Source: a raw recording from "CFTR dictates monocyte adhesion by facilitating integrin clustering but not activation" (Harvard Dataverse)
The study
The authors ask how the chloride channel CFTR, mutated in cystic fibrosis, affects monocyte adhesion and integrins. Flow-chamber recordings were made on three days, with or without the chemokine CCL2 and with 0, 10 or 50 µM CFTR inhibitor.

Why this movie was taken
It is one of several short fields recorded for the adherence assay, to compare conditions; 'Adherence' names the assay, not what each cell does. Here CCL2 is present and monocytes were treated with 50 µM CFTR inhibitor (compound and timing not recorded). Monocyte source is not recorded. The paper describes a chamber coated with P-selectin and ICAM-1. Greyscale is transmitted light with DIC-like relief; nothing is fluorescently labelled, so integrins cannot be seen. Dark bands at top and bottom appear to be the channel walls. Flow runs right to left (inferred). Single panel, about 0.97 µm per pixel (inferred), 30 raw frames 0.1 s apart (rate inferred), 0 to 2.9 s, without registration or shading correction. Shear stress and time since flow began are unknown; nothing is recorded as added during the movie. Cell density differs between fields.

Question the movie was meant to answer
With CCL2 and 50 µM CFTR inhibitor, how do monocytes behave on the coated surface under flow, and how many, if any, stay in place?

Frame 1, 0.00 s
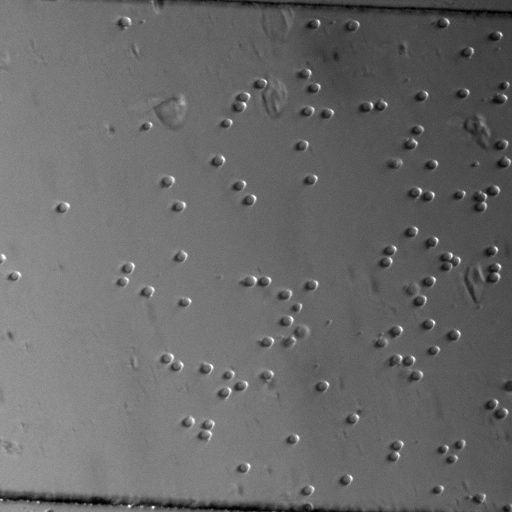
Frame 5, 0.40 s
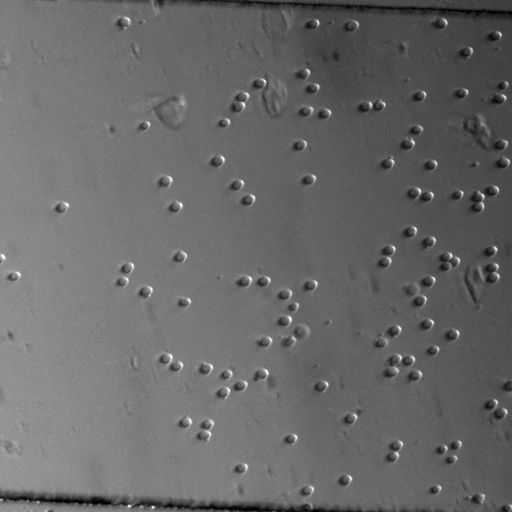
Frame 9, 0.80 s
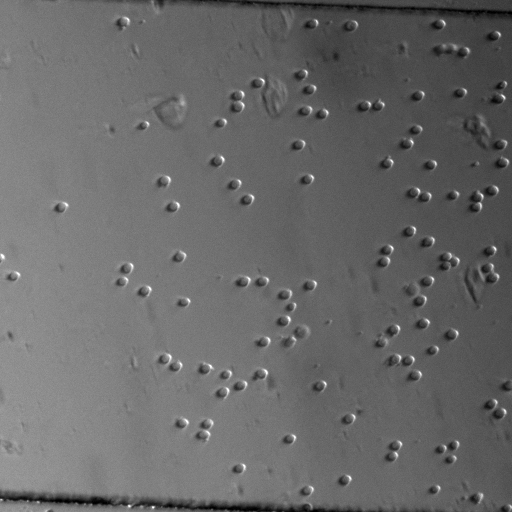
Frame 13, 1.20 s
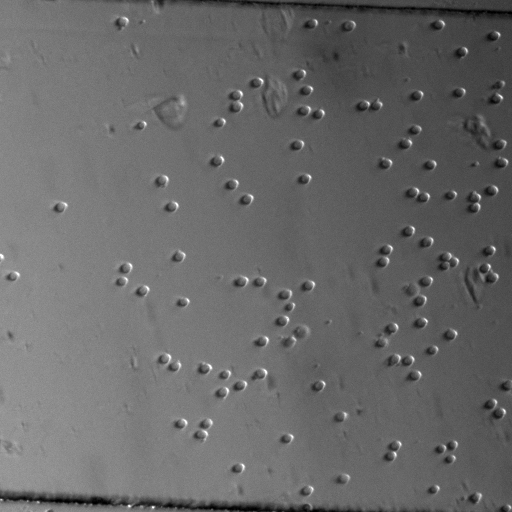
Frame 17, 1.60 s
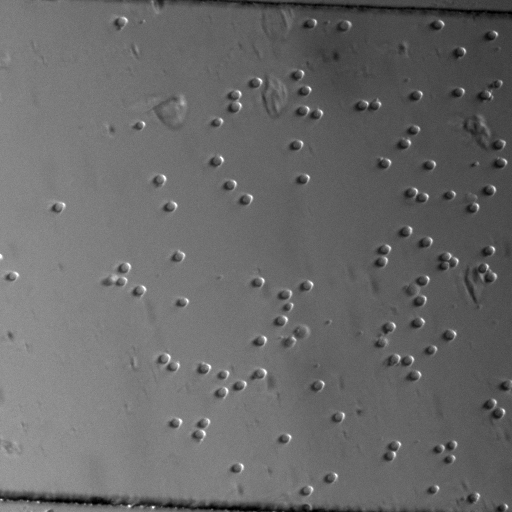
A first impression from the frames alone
A middle speed of about 20 to 45 µm/s recurs between rolling and free flow. Most cells roll at about 3 µm/s, and fully released cells travel at more than 0.6 to 1 mm/s. Several cells instead move for 0.1 s or longer at about 20 to 45 µm/s, often softly focused, before being caught or swept off. This is far too slow for a free cell beside the surface, so something must still hold them. In other leukocyte work, a cell drawing out a thin membrane tether moves downstream while still anchored. That is a plausible reading here, and the soft focus fits a cell lifted slightly from the coating. The state could be a common gateway to both capture and loss, so 'slip' and 'capture' may be the same tethered state with different endings. Very brief repeated bonds are an alternative.

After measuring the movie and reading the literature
Intermediate cell speeds are brief jumps, not a class
Some rolling monocytes do briefly move at 20 to 45 micrometres per second, but in five movies these speeds form the tail of one continuous distribution, a mixture of short forward jumps and a few cells just caught or about to be lost, rather than a separate middle state.

The first reader saw monocytes moving at 20-45 um/s, between rolling and free flow, and proposed one tethered state serving as gateway to capture and loss. The movements are real. A separate class is favoured in 0 of 5 rolling movies. What holds the cells cannot be tested: no membrane label, unknown shear, and 0.1 s frames.

Most cells rolled at about 3 um/s. The main movie has 20 steps of 2-4.7 px (19-46 um/s) on 15 tracks, and no backward step of that size among 2,882, so noise and drift are not the cause. Blurred test cells were detected. Counts fall from rolling upwards with a flat shoulder but no peak. A smooth tail expected 12.9 steps at 20-45 um/s in the main movie and 18 were seen (P=0.10); pooled, 131 and 143 (P=0.16). Adding a bump worsened BIC by 9 and 14. The small excesses go against me; five of the main movie's steps come from one cell.

The steps are a mixture. Eight of 20 are single jumps in cells that roll on. Fifty-one such jumps across six movies return towards rolling within 0.2-0.3 s after about 4 um; their peak is partly built in by selection. Four of 20 follow apparent captures, one doubtful; three are cells slowing from the first frame. The last five belong to one cell that moved steadily at 30 um/s for half a second between capture in frame 1 and loss in frame 7. A doublet near the upper wall also moved at about 30 um/s before being swept off. So mid speeds do occur around capture and loss, and automatic counts in a crowded field point that way (9 of 31 arrivals), though several of those are identity errors. One released cell left directly from slow rolling.

Averaging matters: a few milliseconds of free flight inside a 0.1 s frame would read as 30 um/s, and I did not separate this for single steps. It cannot explain the sustained runs. Soft focus is weak evidence of lift, since several soft cells are part-exposure images. A neighbour could be the anchor, but 46% of cells have one close by.

Jumps occur in two vehicle fields at similar rates, so they do not need the treatment. Tether breakage gives microjumps in neutrophils on P-selectin (PMC4928115), and 6-40 um/s is quoted for physiological tether pulling (PMC8230032). I conclude ordinary jerky rolling, probably limited by bonds or tethers. The source paper could not be opened; its record does not mention this.

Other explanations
1. Distinct tethered 'gateway' state shared by capture and loss (first reader). For: one cell at ~30 um/s for ~0.5 s from capture to loss, and a doublet before loss; 9 of 20 mid steps border capture or loss; in crowded field 1, 9 of 31 automatically called arrivals and 6 of 20 departures had a step of 2 px or more in the nearest three, against 2.1% of ordinary windows, though part of this is identity error. Against: no middle class favoured in 5 of 5 movies; 8 of 20 steps are in cells that simply roll on; the cell released in frame 16 left from 0.6-0.8 px/frame. Mid speeds may be enriched at capture and loss, but a discrete state is about 10% likely.

2. Frame averaging: a few ms of free flight at ~1 mm/s averages to ~30 um/s over 0.1 s. For: many are single-frame steps. Against as a full account: sustained runs and the 0.2-0.3 s decay. Smear-versus-double-image fitting was not run. About 30% for an important share of single steps.

3. Secondary capture: the anchor is a neighbouring cell. For: sustained, newcomer and recaptured cells lie 14.4, 12.0 and 9.9 px from another cell; six isolated jumps lie 21-43 px from one. Against: 46% of all cells have a neighbour within 18 px. About 35% for the captures; too few cases to test.

4. Tracking or drift artefact: rejected for the inspected cases; it does affect automatic arrival counts in field 1.

5. Soft focus as proof of lift: weak. Part-exposure and motion blur explain several soft cells (frames 1, 7, 16, 17). Lift is not excluded for the sustained cell and doublet.

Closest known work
PMC4928115 (opened), nearest: mouse neutrophils on P-selectin at 6-10 dyn/cm2; each tether break gives a short forward microjump, with load-bearing tethers 2-30 um long. Same: short jumps at ~0.1 s frame scale in rolling leukocytes. Differs: labelled neutrophils, tethers seen, known shear, no integrin ligand; it says tethers and slings on more complex substrates had not been studied.

PMC8230032 (opened in passages): review; tether pulling at 6-40 um/s called physiological, elongation rate not constant, tethers failing after about 0.3 s in one method. Same: speed range, time scale. Differs: neutrophils, micromanipulation. It cites Schmidtke & Diamond 2000, which could not be opened.

PMC3656870 (opening of abstract only): THP-1 monocytic cells on VCAM-1, AFM, elongated membrane tethers. PMC8280113 and PMC5349612 (search results only): rolling and tethers in other cells.

Left as new: only that similar jumps are seen in unlabelled monocytes on this coating, and the one or two steady mid-speed runs; neither is established as a new phenomenon.

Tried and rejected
Automatic arrival/departure analysis in crowded field 1 gave 9 of 31 arrivals and 6 of 20 departures with a step of 2 px or more, against 2.1% of ordinary windows. This favours the first reader, but the image strip shows several 'arrivals' are neighbour or debris identity errors, so it is reported and not relied on. The same filter found 0 arrivals in the main movie because real newcomers land beside other cells; those were sorted by hand. Patch tracking of the frame 1-7 cell is valid only in frames 2-6; elsewhere it locked onto the upstream neighbour. The first histogram included debris and was replaced.
NOT RUN: smear-versus-hop fit of single steps; per-cell (not per-step) bootstrap of the distribution. NOT POSSIBLE: tether imaging, shear or actin perturbation.

